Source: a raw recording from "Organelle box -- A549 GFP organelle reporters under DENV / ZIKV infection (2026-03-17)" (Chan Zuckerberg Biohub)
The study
Live A549 human lung adenocarcinoma cells, each well carrying one GFP-tagged marker (NPM1, H2BC21, ACTB, SLC3A2 or G3BP1), were imaged in 3D on a spinning-disk confocal with dengue virus, with Zika virus, or uninfected (two replicate wells). The collection allows organelles and cell shape to be compared across these conditions.

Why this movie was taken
It is one of 9 fields of the dengue well C3 filmed with this marker; fields may overlap and are not independent replicates. It was not chosen for what it shows and may be uneventful. Left: GFP-tagged ACTB (actin cytoskeleton marker), as the archive's maximum projection, which may not span the whole cell depth; gamma 0.7, fixed contrast, brightest parts can saturate. Right: label-free phase, one plane, reconstructed from brightfield. No channel reports which cells are infected. Five frames at 0, 6, 12, 18 and 24 h after the first; filming began a few hours after virus addition, dose not given. 0.353 µm per pixel. Cells can move, divide or detach unseen between frames. Bleaching, drift and focus are uncorrected.

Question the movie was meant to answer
Do ACTB-GFP signal, cell shape and cell number change over 24 h in a dengue-exposed well, and if so how, compared with uninfected and Zika wells?

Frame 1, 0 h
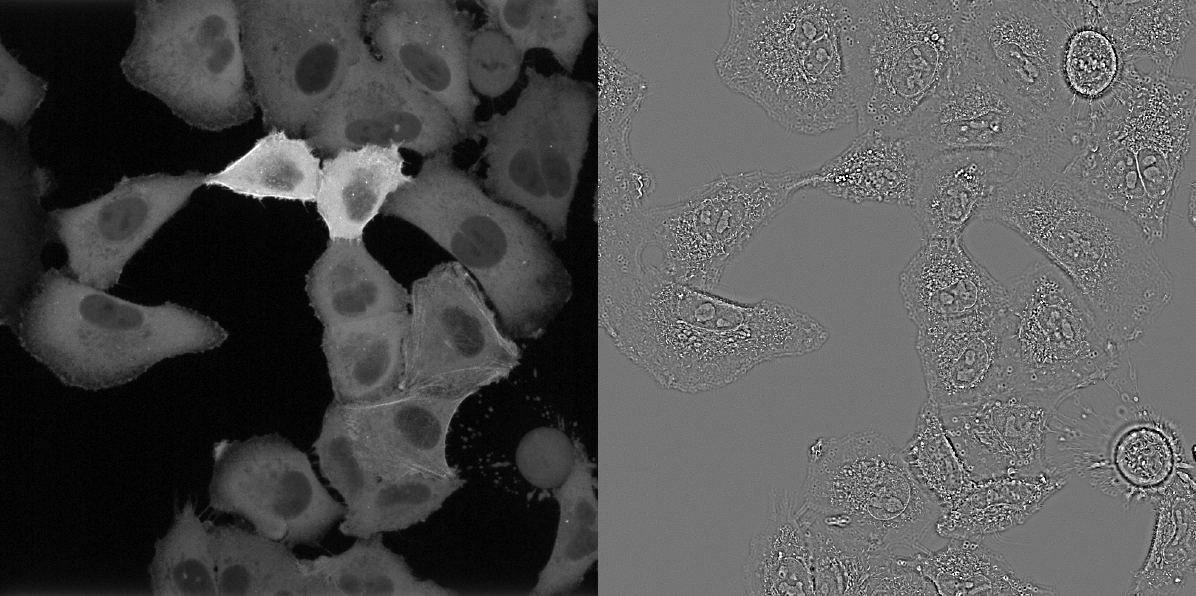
These are A549 lung epithelial cells, spread and attached to one another in a patchy sheet with open substrate between groups. Their shape depends on actin cycling between soluble monomers and filaments: cortical filaments hold the membrane under tension, edge protrusions drive spreading, and contractile bundles pull on adhesions. ACTB-GFP reports both pools, so much of the even cytoplasmic signal is probably unpolymerised actin, while nuclei stay dim because actin is actively exported from them.

Most cells are flat, with intact nuclei and nucleoli in phase and short actin spikes along free edges. Two in the lower cluster carry straight stress fibres, a sign of tension. Two adjoining cells are far brighter, with spiky margins; they probably express more tagged actin, perhaps as sisters, and this cannot be read as infection. The left one already holds a taut actin bundle, about 35 µm long, along its edge facing the main gap. Two cells have rounded up. The upper one has an uneven actin-poor band across its middle, as a metaphase plate would leave by displacing cytoplasm, so it is probably dividing. The lower one is ringed by actin-containing strands and spots, probably retraction fibres and adhesion remnants, which fits mitotic rounding but also early detachment.

Dengue virus enters by endocytosis and replicates on ER membranes. In endothelial-derived cells it alters actin organisation and lowers Rac1 activity even early (PMC7088618), so this frame is a starting reference rather than a virus-free baseline.

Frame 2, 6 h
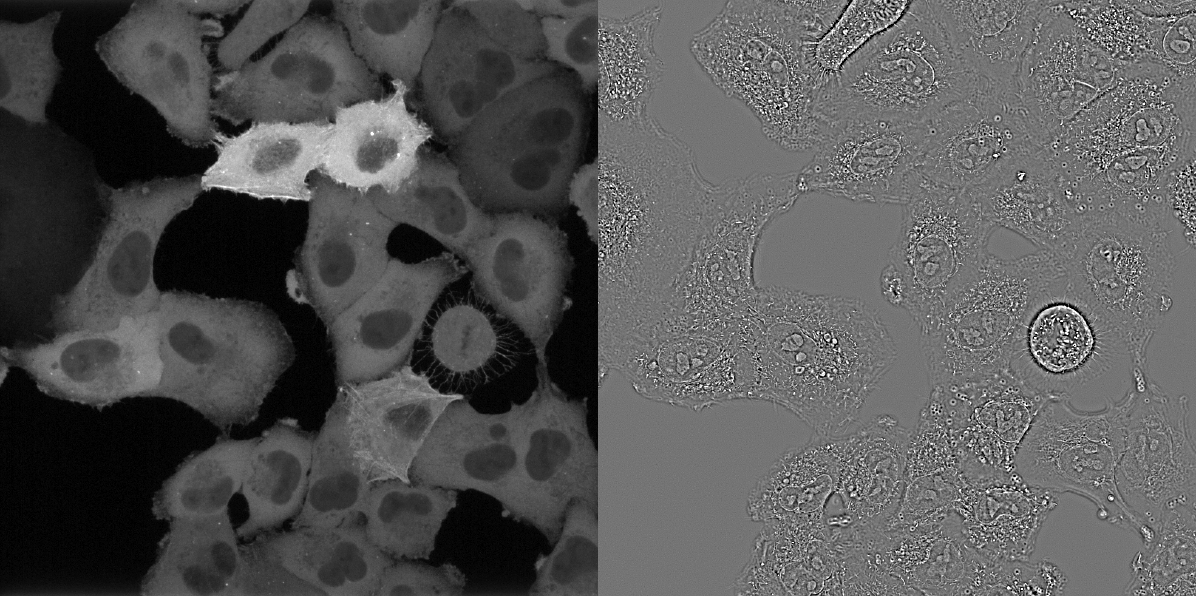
The sheet is remodelling and probably still proliferating, with no sign of collapse. The lower rounded cell is gone, and two flat, adjoining cells now occupy about the same place. They are probably daughters that respread after division, which favours the mitotic reading over detachment, though the division itself fell between frames. The upper rounded cell has gone too, but its daughters cannot be told from the flat cells around it. Another cell has rounded up beside the central column, where the upper stress-fibre cell lay, so that cell has probably dismantled its bundles to divide. Fine actin-containing retraction fibres still tether it to the substrate, where they would guide respreading, and a faint central band inside it may be a metaphase plate.

The bright pair stays attached and has spread. Its left cell keeps the straight actin bundle along the edge facing the gap, as expected where actomyosin tension spans a free margin between anchor points. In the lower cluster, the other stress-fibre-bearing cell is now brighter and spiky; if it is the same cell as before, contraction may have thickened it and concentrated its actin.

Nuclei remain intact and no net cell loss is evident, so no clear dengue cytopathic effect shows, though infection is unreported.

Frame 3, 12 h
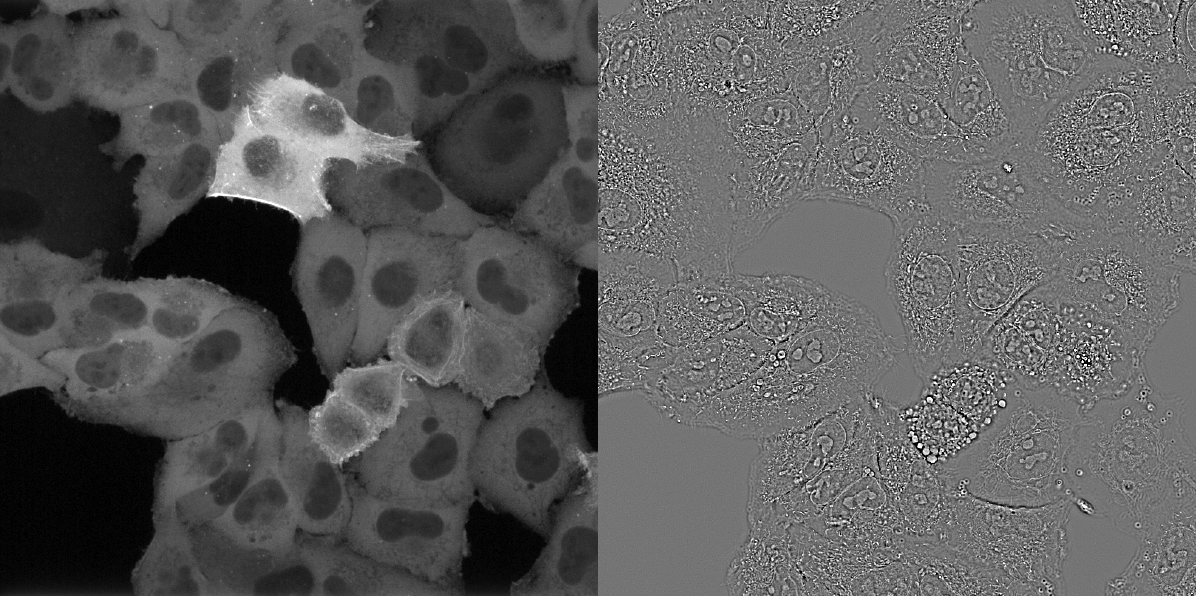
The sheet is filling in, through division and probably migration into the field. More nuclei are present, cells now occupy former bare substrate at the upper left, and the small opening in the central column has closed.

Two adjoining cells replace the tethered rounded cell, which supports mitosis over detachment. They differ in actin signal, however, so they may not be sisters. Below them, a compact, actin-rich pair shares a sharp junction where the stress-fibre-bearing cell was. They are probably its daughters, still poorly spread. Phase shows rounded blebs or vesicles around them, which could mean incomplete respreading after division or early stress.

The bright pair remains attached but has rearranged, and one cell extends a tapered process packed with parallel actin bundles. The cable facing the gap persists and now bows inward, as expected if line tension pulls between its anchors.

Nuclei look intact and adhesion is retained, so no widespread dengue cytopathic effect is evident.

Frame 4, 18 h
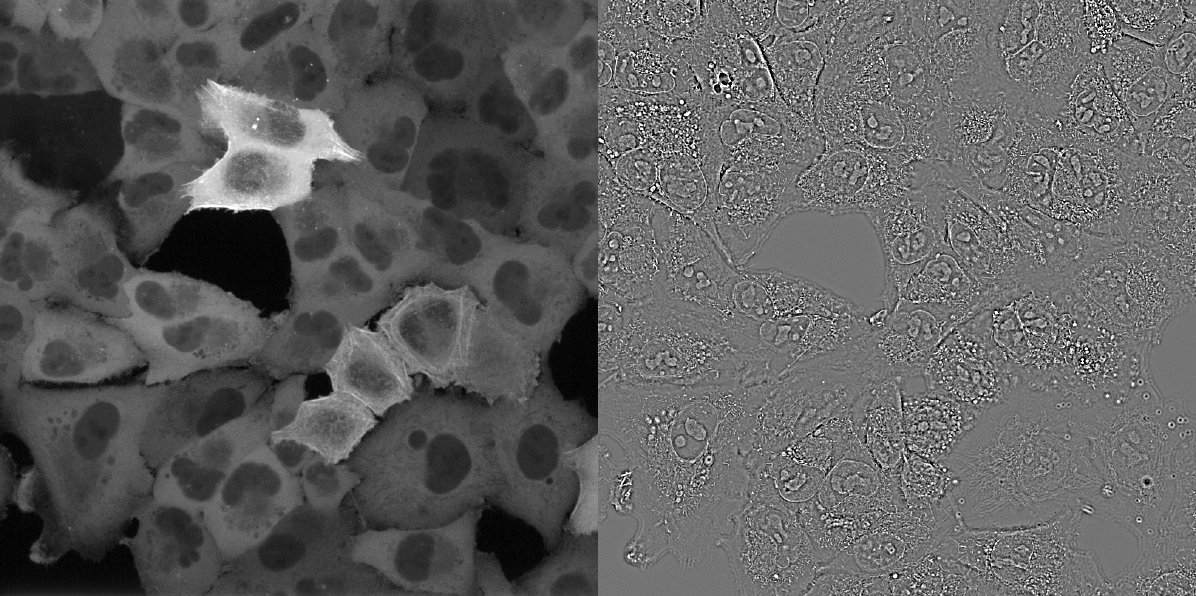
The sheet is closing its gaps mainly by spreading and migration. A very broad, thin cell now covers most of the bare substrate at the lower left. It either crawled in from outside the field or flattened from the neighbouring island, whose cells have separated along a narrow cleft and rearranged. Small actin-free inclusions beside its nucleus are probably vacuoles or lipid droplets, neither specific to dengue.

The compact actin-rich pair has flattened into polygonal cells with cortical bundles and spiky margins, and the blebs or vesicles around them in phase are largely gone. This favours slow respreading after division over early stress, and shows that adhesion and contractility are working. Beside them, the brighter of the two cells that replaced the tethered cell encloses two nuclear lobes abutting along a line in phase. It may be binucleate, so whether that division fully separated its daughters is open.

The bright pair has shortened its tapered process. Its gap-facing cable persists but is shorter and straighter as the opening narrows, consistent with continued tension while neighbours advance.

Most nuclei look intact, but a very large cell on the right holds several lobes or nuclei, as after failed cytokinesis or fusion. No net cell loss or general actin collapse is evident. Any infection present has not visibly disrupted the sheet.

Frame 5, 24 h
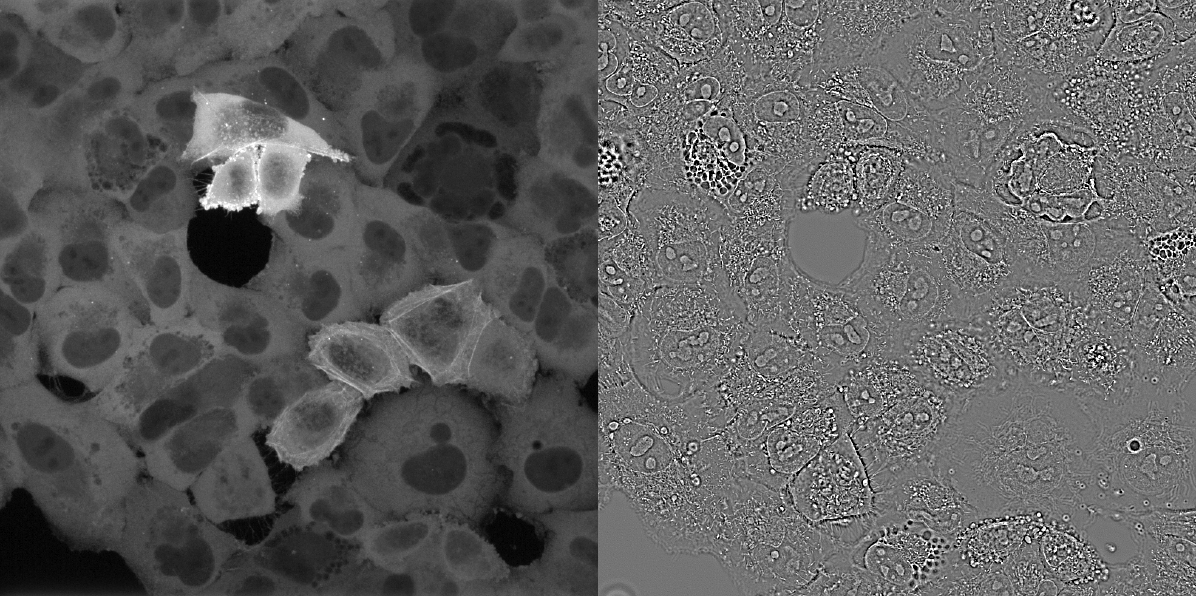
The sheet keeps proliferating and closing its gaps, but several cells now look vacuolated. The lower bright cell has probably divided. Two small cells fill its place, sharing a sharp junction, with beaded, actin-rich margins and retraction fibres on one side, as in daughters still respreading. Its gap-facing cable is gone, as expected if rounding dismantled it. The opening has halved to about 630 µm² and become round, suggesting evenly distributed edge tension. Its dimmer border cells show no obvious actin ring, so crawling may contribute as much as purse-string contraction.

A cell left of the bright group now has clustered actin-excluding vesicles around its nucleus, refractile in phase. The very large cell to the right, probably the multilobed one seen 6 h earlier, is now ringed by bigger ones around its nuclear lobes, and similar clusters appear at the left, right and lower edges. They could be swollen endosomes, dilated ER or lipid droplets. Flavivirus infection can vacuolate cells: Zika virus makes large ER-derived vacuoles (PMC6971992). Three uninfected fields reached a similar density without such coarse clusters, so crowding alone is a weaker explanation, though nothing here marks infection.

Most cells remain spread, without general actin collapse or evident net loss. One very thin, faint cell at the left edge is no longer visible; it may have moved out, been covered or detached.

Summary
These A549 cells keep a sheet together by balancing cortical actin tension, adhesion and edge protrusion, and they dismantle and rebuild that machinery to divide. At 0 h the sheet was patchy, with two rounded cells, one with a plate-like band. By 6 h two flat neighbours, probably daughters, had replaced the other, while a third rounded cell stood tethered by retraction fibres with a possible metaphase plate. By 12 h adjoining cells filled its place, and a compact actin-rich pair appeared nearby. That pair had flattened by 18 h, with cortical bundles restored.

Spreading, division and probably immigration filled most of the bare substrate. A taut actin cable bordered the main gap from 0 to 18 h. It was gone by 24 h, when two small bright cells, probably daughters, lay there and the gap had become small and round. Coarse vesicle clusters were prominent in several cells at 24 h, including a very large cell already multilobed at 18 h. No general actin collapse or widespread detachment appeared.

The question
Cell number rises: by eye about 26 nuclei become nearly 60, although immigration contributes. Cell-covered area grows from about 57 to 95% of the field, while the typical ACTB-GFP level within cells stays nearly constant. Three uninfected fields from two wells behave alike, filling from 44–61% to 92–97% with little change in typical signal. Dengue exposure therefore shows no detectable effect on spreading or overall ACTB-GFP here; unequal expression and uncorrected bleaching limit finer claims. One Zika field filled less, from 64 to 85%, with a slight fall in signal.

Vacuolation is the main difference. Coarse vacuoles appear at 24 h in this field, in another dengue field and in the Zika field, but not in the three uninfected fields, whose inclusions stay small. The other dengue field and the Zika field also contain blebbed, probably dying cells. This favours a virus-related effect, but there is one well per virus, few fields were compared, and infected cells are unidentified.

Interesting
1. Several cells carry clustered actin-excluding vesicles at 24 h while neighbours do not. Patchy infection is now the leading explanation, since uninfected fields lack them; lipid storage or stress remain possible. Zika virus induces extensive ER-derived vacuoles before paraptosis-like death (PMC6971992), which may be a parallel. Staining for dengue NS3 or dsRNA together with ER, endosome and lipid-droplet markers, in infected and uninfected wells, would test this.

2. One probable daughter in the lower right carries a round actin-poor body, about 6–7 µm wide, beside its nucleus from 6 to 24 h, and becomes very broad. It is as dim as the nucleus and not refractile in phase, which favours a micronucleus from chromosome missegregation over a vacuole. Its probable sister has a smaller body from 12 h, but by 24 h a small body there is refractile, more like a droplet or vacuole. My confidence is moderate. DNA and lamin labels with frequent imaging would decide, and control wells would show whether virus matters.

3. The closing gap becomes round after its bright cable disappears. In other epithelia, concave edges favour purse-string closure and convex edges favour crawling (PMC12527913), so tension may be shared among dimmer cells, but crawling may still dominate. Rounding is clear, but the mechanism is uncertain. Live myosin II imaging, laser cuts at the edge, and myosin or Arp2/3 inhibition would separate these.

